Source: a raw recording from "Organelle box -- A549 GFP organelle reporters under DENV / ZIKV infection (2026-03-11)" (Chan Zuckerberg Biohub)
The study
Live human A549 lung adenocarcinoma cells, each well carrying one GFP-tagged organelle marker, were imaged in 3D every 6 h on a spinning-disk confocal, in two uninfected wells and in wells given Dengue or Zika virus. The collection allows organelles to be compared across these conditions.

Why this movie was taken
It is one of 17 uninfected control fields with this marker (wells A2 and B2); this one is from well A2 and received no virus. Left: GFP-tagged LAMP1, a lysosome marker, as the archive's maximum projection, which may not span the whole cell depth; gamma 0.7, and the brightest parts can saturate. Right: label-free phase, one plane of the same field. 0.353 µm per pixel. Only 4 frames, at 0, 6, 12 and 18 h after the first; the archive says only that filming began a few hours after virus was added to the infected wells. Cells can move, divide or detach unseen between frames. No correction for bleaching, drift or focus was added. The field was not chosen for what it shows and may be uneventful.

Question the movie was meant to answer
Without virus, how do the LAMP1 signal, its distribution in the cells, and cell shape and number compare across 18 h, as a baseline for the infected wells?

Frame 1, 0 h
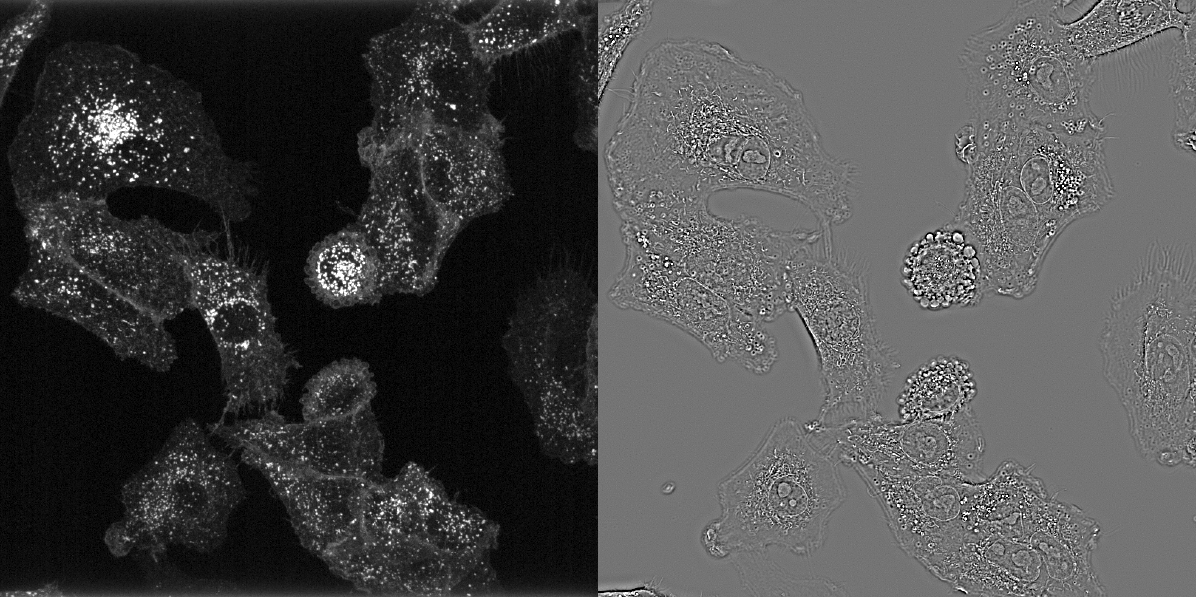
These A549 cells, a lung epithelial cancer line, are running their normal degradative system without virus. LAMP1 is a heavily glycosylated membrane protein that lines late endosomes and lysosomes, where material from endocytosis and autophagy is broken down. In other cells, dynein draws these organelles along microtubules toward the cell centre and kinesins carry them outward, so their position reflects nutrient state (PMC8938454), adhesion and shape. The movie asks how much lysosomes and cells vary over 18 h on their own, the yardstick for Dengue and Zika wells.

At the start, most cells are spread and attached in small islands with open substrate between them. Lysosomes appear as discrete puncta excluded from the nuclei, but their arrangement differs by cell: the largest, flattest cell, which seems to hold two overlapping nuclei, packs them beside that pair; an elongated neighbour rings its nucleus with them, and others scatter them. Fainter LAMP1 along cell borders and fine edge fibres fits a plasma-membrane pool. In HeLa cells, most newly made LAMP1 passes through the plasma membrane before reaching lysosomes (PMC13193097), so this is probably protein in transit or delivered by lysosome exocytosis, perhaps enhanced by tagged-protein expression.

Two cells are rounded with knobbly, blebbed surfaces; one holds dense, bright lysosomes, the other sparse, dimmer ones. They could be dividing, dying or poorly attached, and one frame cannot say which. Rounding therefore occurs here without infection.

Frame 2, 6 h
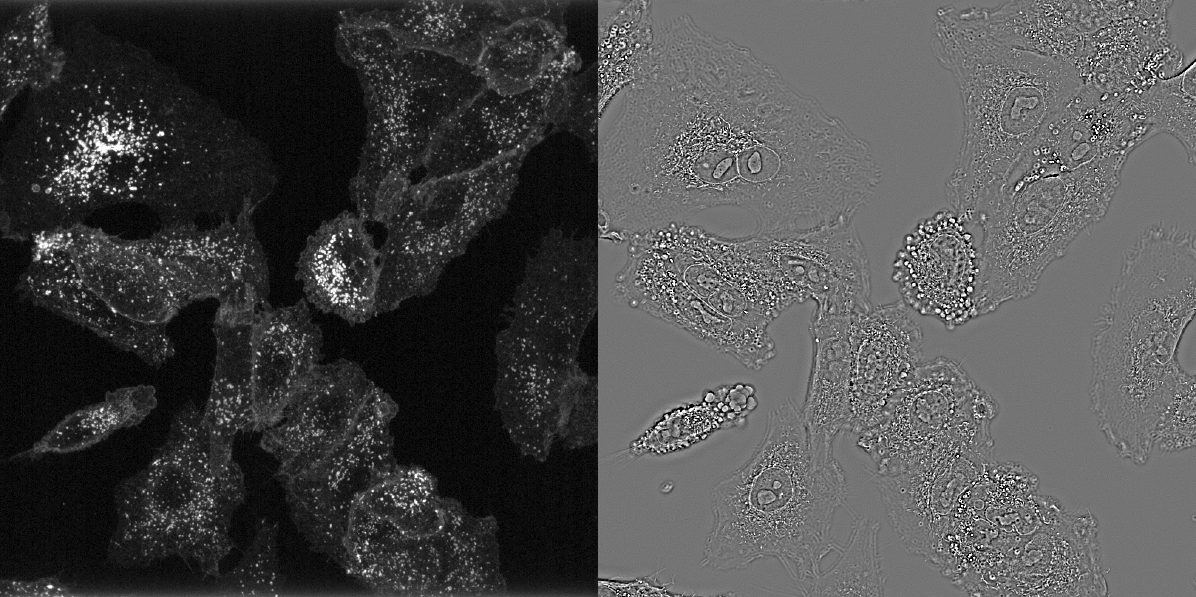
The uninfected cells are moving and changing shape, and their lysosomes are being rearranged with them. The largest cell keeps its dense LAMP1 cluster beside the nucleus but now extends a broad, thin lamella almost free of puncta, so its lysosomes did not follow the advancing edge, probably because dynein-driven retention near the nucleus outweighs outward transport.

The bright rounded cell remains single, still blebbed but larger and flatter, its lysosomes now massed to one side of a darker area that is probably the nucleus. Mitosis usually takes about an hour, so one long division is unlikely, and the retained LAMP1 and partial spreading argue against completed death. The dimmer rounded cell is no longer recognisable at its old site; it may have spread into the adjoining island, but tracking is uncertain.

An elongated, blebbed cell occupies formerly open substrate, with a thin tail suggesting migration. LAMP1 remains punctate in most cells, with no field-wide collapse or dispersal.

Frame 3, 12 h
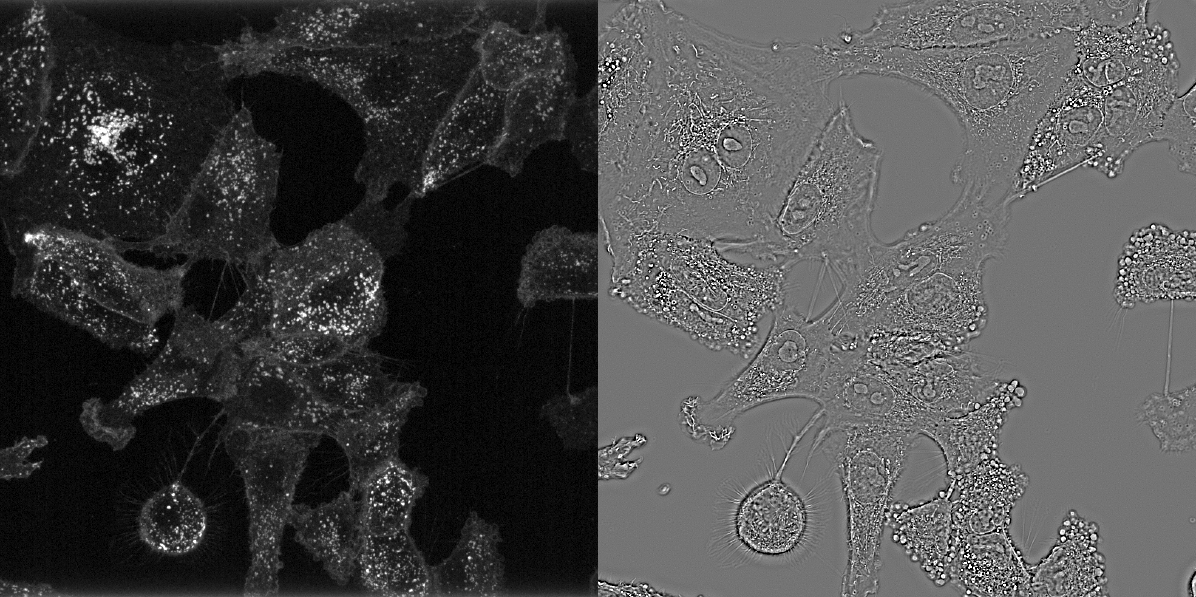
The bright blebbed cell has probably respread: a flatter cell near its old site, now joined to the central island, carries the same dense crescent of lysosomes beside its nucleus. If so, its rounding was largely reversible, which further weakens the case for death, although knobs remain along its free edge.

A different cell has become a smooth sphere about 25 µm across, probably entering mitosis. Fine retraction fibres radiate from it over ground where a spread cell with one nucleus sat at 6 h, and LAMP1 puncta surround a darker interior. In mitosis, cortical tension rounds the cell while fibres keep its anchorage. HeLa cells made to lose adhesion in interphase also leave such fibres (PMC10165398), and no chromosomes are visible, so detachment remains possible.

The islands have rearranged, with gaps opening and thin strands linking separating cells. At the far edge, a broad flat cell with a neighbour partly in view has given way to a compact, blebbed cell and a flat one joined by a thread; these may be the same pair pulling apart, since both places were already occupied by cells at 6 h.

The binucleate cell has drawn its lysosome core slightly tighter against its two nuclei, half of its bright LAMP1 signal now lying within about 10 µm of the core's peak, while other puncta lie farther out. Blebbing and lysosome repositioning thus vary widely without virus.

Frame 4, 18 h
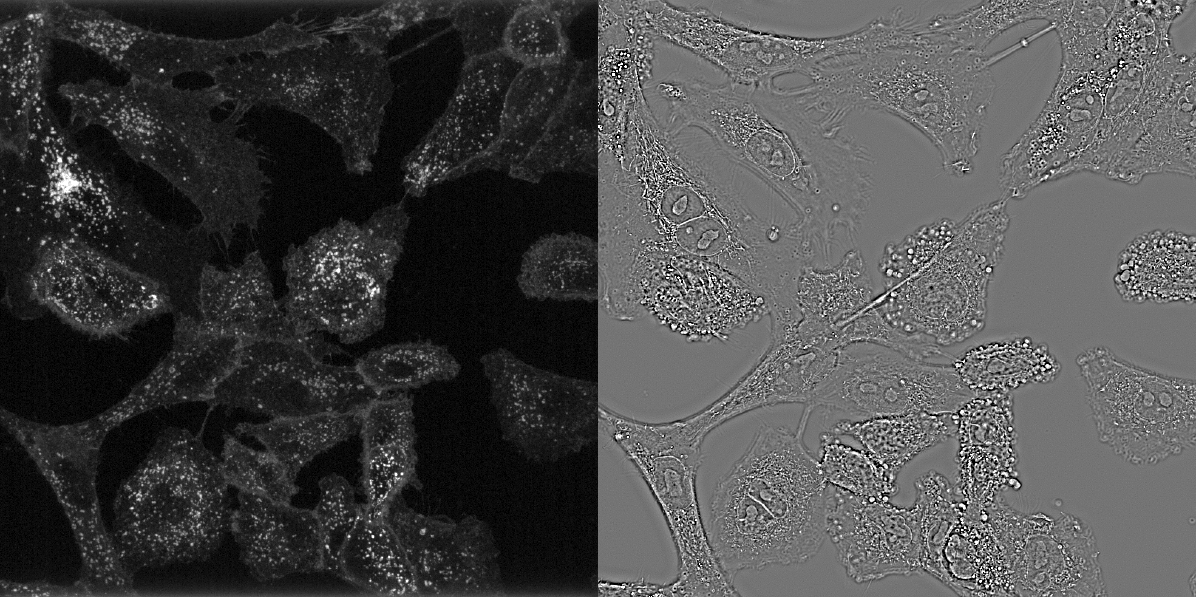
The smooth sphere has probably come through mitosis but not separated into two cells. Where it sat, still tied to the island by a strand, LAMP1 puncta fill one broad, flat cell around a single nuclear area that a straight line about 12 µm long divides in two, each half with its own nucleoli. The same kind of line marks where the two nuclei touch in the older binucleate cell, and the LAMP1 that lights other cell borders is missing along it. At 6 h the cell here had one nucleus, so nuclear division with failed or reversed cytokinesis fits best, as furrow regression is known to leave multinucleate cells (PMC6784142). A folded nucleus, or daughters with an unseen border, remain possible.

The older binucleate cell has narrowed as a gap opened beside it, yet its dense lysosome core stays beside the nuclei, as expected if the core is held near the microtubule-organising centre. Its neighbour has polarised, spreading a wide lamella with few puncta while its lysosomes stay near the nucleus. In the formerly rounded bright cell, the lysosome crescent has loosened into scattered puncta, and knobs crowd one margin again.

At the far edge, the connecting thread is gone and one partner has spread while the other stays compact and blebbed. Lysosomes remain punctate through 18 h without virus, but typical puncta are now about a quarter dimmer than at the start, as in other uninfected fields, so infected wells need time-matched, population-level comparison.

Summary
LAMP1 lines late endosomes and lysosomes, whose positions are known from other cells to depend on inward dynein and outward kinesin transport. Without virus, these organelles stayed punctate for 18 h while the cells continually reshaped. At 0 h, most cells were spread in islands, some with lysosomes packed beside the nucleus and others with them scattered; two were rounded and blebbed. By 6 h, the largest cell, which has two nuclei, had spread a lamella with few lysosomes, and the bright rounded cell had flattened somewhat with its lysosomes massed to one side. By 12 h, that cell had probably respread into the central island, while another had become a sphere on retraction fibres. By 18 h, one broad, flat cell with what look like two touching nuclei occupied the sphere's site. This favours mitosis over detachment and suggests that cytokinesis failed or reversed, though neither step was caught. The older binucleate cell narrowed but kept its lysosome core, probably held near the microtubule-organising centre. Islands had rearranged, with long strands linking some cells.

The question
Largely, within one field. All four frames show LAMP1 puncta outside the nuclei, with fainter signal at cell borders and no field-wide collapse, dispersal or swelling. The signal was not constant: the brightness of a typical punctum fell by about a quarter over 18 h, while the diffuse cell signal here stayed nearly level. Three other uninfected fields, from both wells, lost 19 to 26% in the same way. Bleaching or altered LAMP1 turnover could each explain this, so a similar fall in infected wells would not by itself show a virus effect. Fewer puncta are detected per area later, but dimming alone could cause that. In position, dense cores, crescents and scattered puncta coexist, and this variety between cells is more obvious than any common change with time. Cell shape changes greatly, especially at 12 and 18 h. Cells covered about 53% of the field at 0 h and 66% at 18 h, with more, smaller profiles. This fits proliferation, but spreading, migration across the field edge and unseen divisions prevent a growth rate; coverage in the other fields ranged from a small fall to a large rise. One field without infected wells gives a baseline range, not a comparison.

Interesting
First, two cells appear binucleate by different routes: the large cell from the start, the other after rounding. The large cell keeps one main lysosome core beside its two nuclei in all four frames, so its centrosomes may be clustered into one organising centre, whereas the newer cell scatters lysosomes around its nuclear pair. The large cell's pattern is clear, the cause a guess, and failed cytokinesis in the second is probable only. DNA, centrosome and microtubule labelling with imaging every few minutes would test it, then nocodazole or dynein inhibition.

Second, knobbly cells are commoner at 12 and 18 h than at 0 h: strongly textured phase signal covers about 29% of cell area at 0 h and 38% at 12 and 18 h. It also rose in one field of the other well but fell in two further uninfected fields, so it is local rather than a general effect of time. Contractile blebbing, crowding or imaging stress could contribute, and some knobs could be vacuoles; at least one such cell probably respread. Use a membrane dye, a death marker, a ROCK inhibitor, and wells imaged only at the end.

Third, broad lamellae at 6 and 18 h hold few lysosomes, whereas other cells scatter them almost to their edges. Migrating or spreading cells may restrict outward transport, or thin lamellae may exclude large organelles. Confidence in the pattern is moderate, in the mechanism low. Imaging every few seconds with labelled microtubules, and forcing kinesin recruitment to lysosomes, would separate these.

